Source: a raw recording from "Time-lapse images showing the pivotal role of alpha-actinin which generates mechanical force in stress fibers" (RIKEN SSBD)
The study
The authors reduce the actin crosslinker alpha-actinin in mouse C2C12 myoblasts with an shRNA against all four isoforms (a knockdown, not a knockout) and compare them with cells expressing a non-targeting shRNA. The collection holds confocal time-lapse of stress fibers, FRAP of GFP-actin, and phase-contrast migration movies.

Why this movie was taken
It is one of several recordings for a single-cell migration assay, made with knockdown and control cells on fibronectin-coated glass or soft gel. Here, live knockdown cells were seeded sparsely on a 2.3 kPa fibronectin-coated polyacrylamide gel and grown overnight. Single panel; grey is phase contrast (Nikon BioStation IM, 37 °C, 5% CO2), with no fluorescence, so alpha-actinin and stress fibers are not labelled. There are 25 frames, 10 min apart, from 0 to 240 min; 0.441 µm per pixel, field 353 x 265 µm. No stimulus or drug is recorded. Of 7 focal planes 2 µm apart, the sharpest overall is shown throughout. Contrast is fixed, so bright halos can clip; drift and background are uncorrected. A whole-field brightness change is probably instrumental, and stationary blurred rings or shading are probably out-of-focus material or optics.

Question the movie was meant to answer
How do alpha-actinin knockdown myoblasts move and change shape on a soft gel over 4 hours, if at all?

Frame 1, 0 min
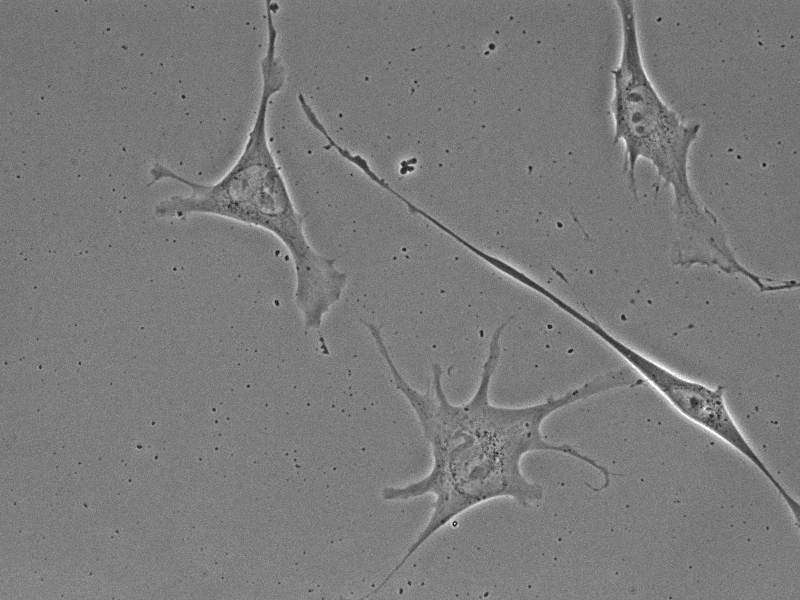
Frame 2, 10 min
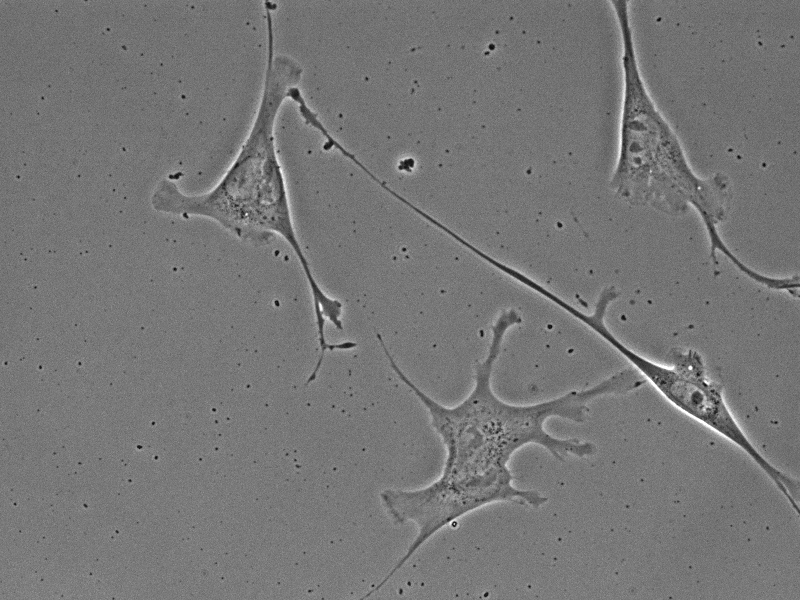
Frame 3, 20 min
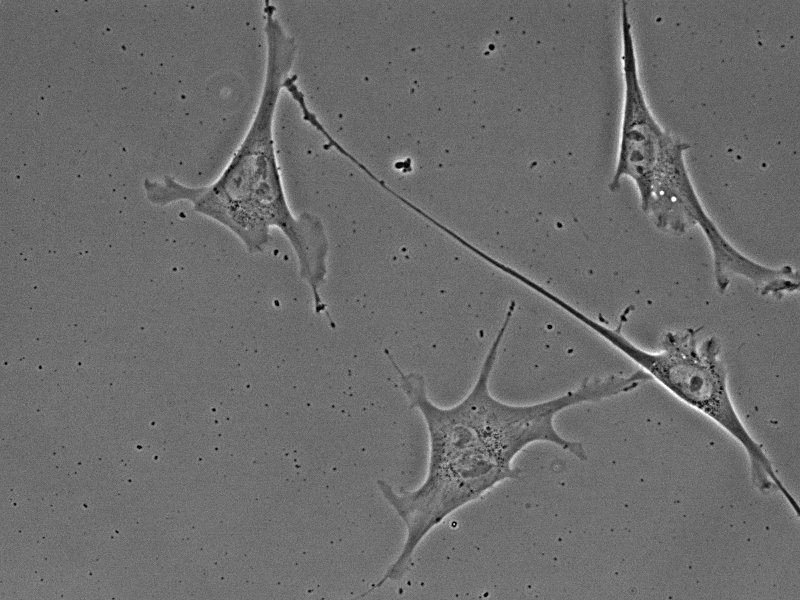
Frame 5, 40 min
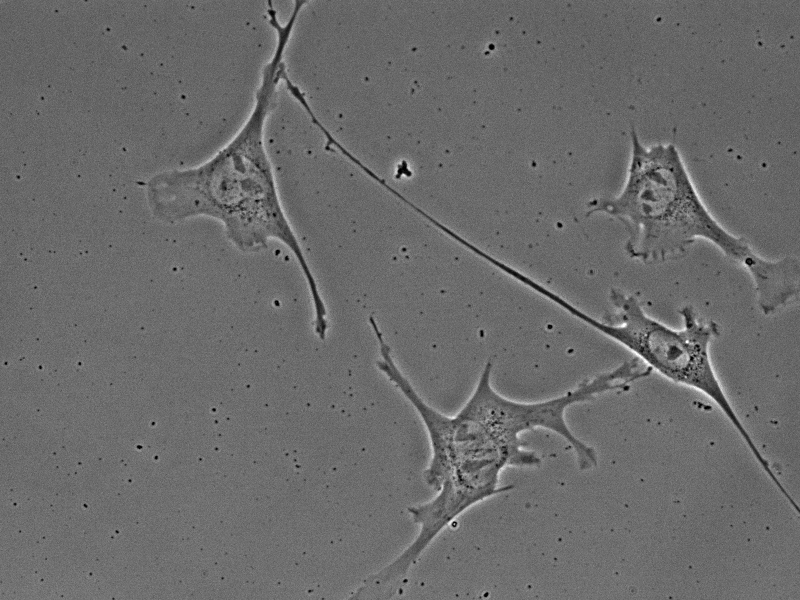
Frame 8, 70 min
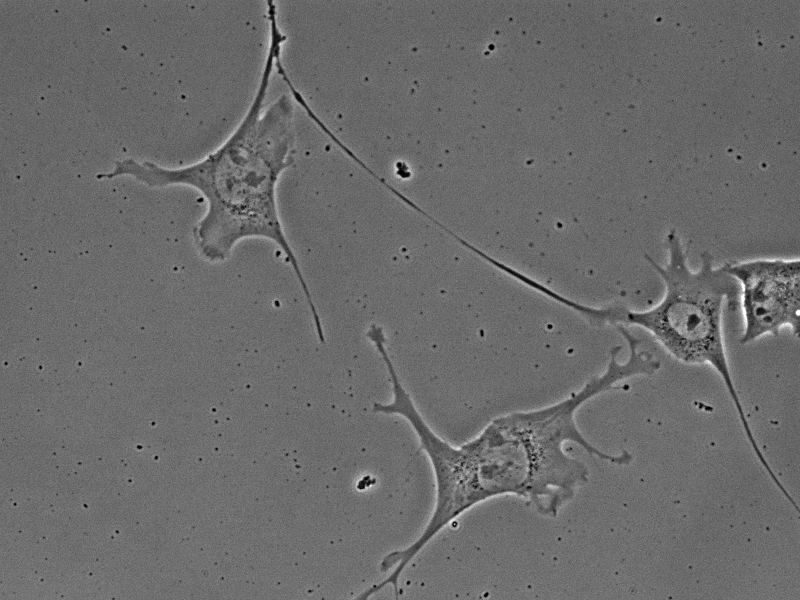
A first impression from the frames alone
The two arms that survive mitosis are the star-shaped cell's longest-lived arms, and they predict the division axis. Frames: the star-shaped cell exchanges most of its arms, but the lower-left arm and the arm toward the spindle cell can be followed from 0 min to rounding at 170 min. Only these two remain as processes on the rounded body. The furrow at 180 min separates daughters along their line, and each daughter refills one of them by 190-200 min. The lower daughter then crawls along the old lower-left track. Established: retraction fibers can orient the spindle and guide respreading in other cells. Inference: adhesion age, more than shape at mitotic entry, may select which arms persist, so motile history from hours earlier could set division direction and the daughters' first paths. The notes report the guidance but not the link to arm age. This is one clear case; the left-hand cell's long-lived upper process agrees only partly.

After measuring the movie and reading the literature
Surviving arms are not the cell's oldest
In one star-shaped muscle precursor cell, two arms survived rounding and its daughters spread back into them, but a third arm that had been visible just as long was absorbed, so being old did not by itself decide which arms survived.

The tests that would establish the claim are missing or went against it. Arm age separates kept from lost processes in 0 of 3 divisions with both history and furrow in view. Adhesions, spindle and control divisions were not available.

A star-shaped C2C12 myoblast on soft gel rounds up and divides after nearly three hours of arm exchange. The visible event is real in this cell: its lower-left and upper-right arms are traceable from the first frame, are the only ones visible at 170-180 min, and are refilled by the two daughters. The field drifts by 0.2 pixel at most. Only one plane of seven is shown, at 10-min intervals, so thin or lifted remnants may be missed; that cannot create the bold arms or the refilling.

The age claim fails because the upper-left arm was also present at 0 min. It swings from about 123 to 200 degrees, replacing its tip, and is absorbed between 160 and 170 min. It is an equally long-visible arm, not an equally old adhesion, and all three predate the movie.

Length does better but not perfectly: the kept arms were the two longest in 2 of 3 frames before rounding; at 150 min the upper-right ranked fourth. The daughters lay at 18-23 degrees on the two thresholds that followed the cell, closer to the whole-cell axis at 160 min (34 degrees) than to the retained-arm line (about 41 degrees). Two rejected thresholds gave 39-47 degrees. The body axis fluctuated widely and whole-cell axis includes the arms. In this cell elongation is therefore an adequate predictor, not a proven better one.

In the left-hand cell, the lower-left process kept until 200 min was absent as such at 40 min, while an original arm was gone by 110 min. In 0204_6 a bipolar cell divides along its length and both daughters refill end processes, while a branch as old in view is drawn in. Other roundings lack history or furrow, and in one every visible arm vanished.

The likely explanation is incomplete retraction along an existing long direction. Its mechanism is inferred here, but the behaviour is known: the nearest paper opened, PMC12193269, ties the axis to regions that detach late, and PMC7614879 describes respreading along retraction fibres. The probable source paper, PMC9958379, was identified but not opened.

What remains is a weak lead: kept arms held direction, while the lost arm swung, in one cell.

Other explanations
(1) Arm age selects arms (about 5%). For: both kept star-cell arms are at least 170 min old; in the left-hand cell the upper process is in the old direction. Against: the equally long-visible upper-left arm is absorbed; the left-hand cell's lower-left process, still there at 200 min, was not there as such at 40 min but was by 80 min, while its original lower-right arm was gone by 110 min; in 0204_6 a branch as old in view as the kept ones is drawn in. Not excluded: true ages before the movie.
(2) Stability of direction or site (about 8%). For: kept arms stay within about 25 deg, the lost one swings about 75 deg. Against or unresolved: confounded with length and long axis; n = 1; tips changed in a kept arm too.
(3) Contact with the spindle cell holds the upper-right arm: the tip reaches or crosses that cell's process in many frames. Cannot explain the lower-left arm; untested.
(4) Spindle position set first, off-pole arms withdrawn: untested, no spindle label.
(5) Knockdown effect: untestable, no control division.
(6) Imaging artefact: drift excluded. One plane of seven is shown, frames are 10 min apart and halos clip, so a lifted or very thin arm may look absorbed. This cannot create the two bold arms or the refilling, but it limits the claim that only two remain.

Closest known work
Nearest opened: PMC12193269 (passages): in HeLa and NIH/3T3 the last long axis before full rounding predicts spindle orientation better than the interphase axis, attributed to better-attached regions detaching late. Same: late-retracting regions mark the axis. Differs: no arm ages, not myoblasts on soft gel.
PMC7614879 (passages): retraction fibres guide the spindle, are a memory of interphase shape, and daughters respread along them. Same as the guidance part.
PMC4910015 (passages): edge retraction and caveolin-1 at retraction-fibre bases orient the spindle; emphasises fast retraction, no arm history.
PMC4872764 (passages): elongated mitotic cells in 3D collagen; cites 3T3 fibroblasts in fibrin that keep long protrusions through division, correlated with the axis. The cited study itself was not opened.
PMC7521479 (abstract only): cell-intrinsic cortical patterning also orients the spindle.
Left as new: only the arm-age link, which fails here. No paper on it was found in my searches.

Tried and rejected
Higher brightness thresholds (180, 200) for the star-cell axis: outlines failed in the overlay; values reported in the details because they lean the other way. Left-hand division outline cut off the upper daughter, so no axis is quoted. Frame 7 mask failed and several early masks miss thin arms. Not usable for arm age: 0207_6 top-edge cell (all arms vanish, furrow out of view); 0204_3, one cell cut by the edge and one already rounding at frame 1 that keeps one process, moves, then divides near-horizontally; 0204_6 second cell, rounded at the edge. The compact bright cell in control 0207_6 is not a division. No further measurement could be added after the check: all 40 calls were used.

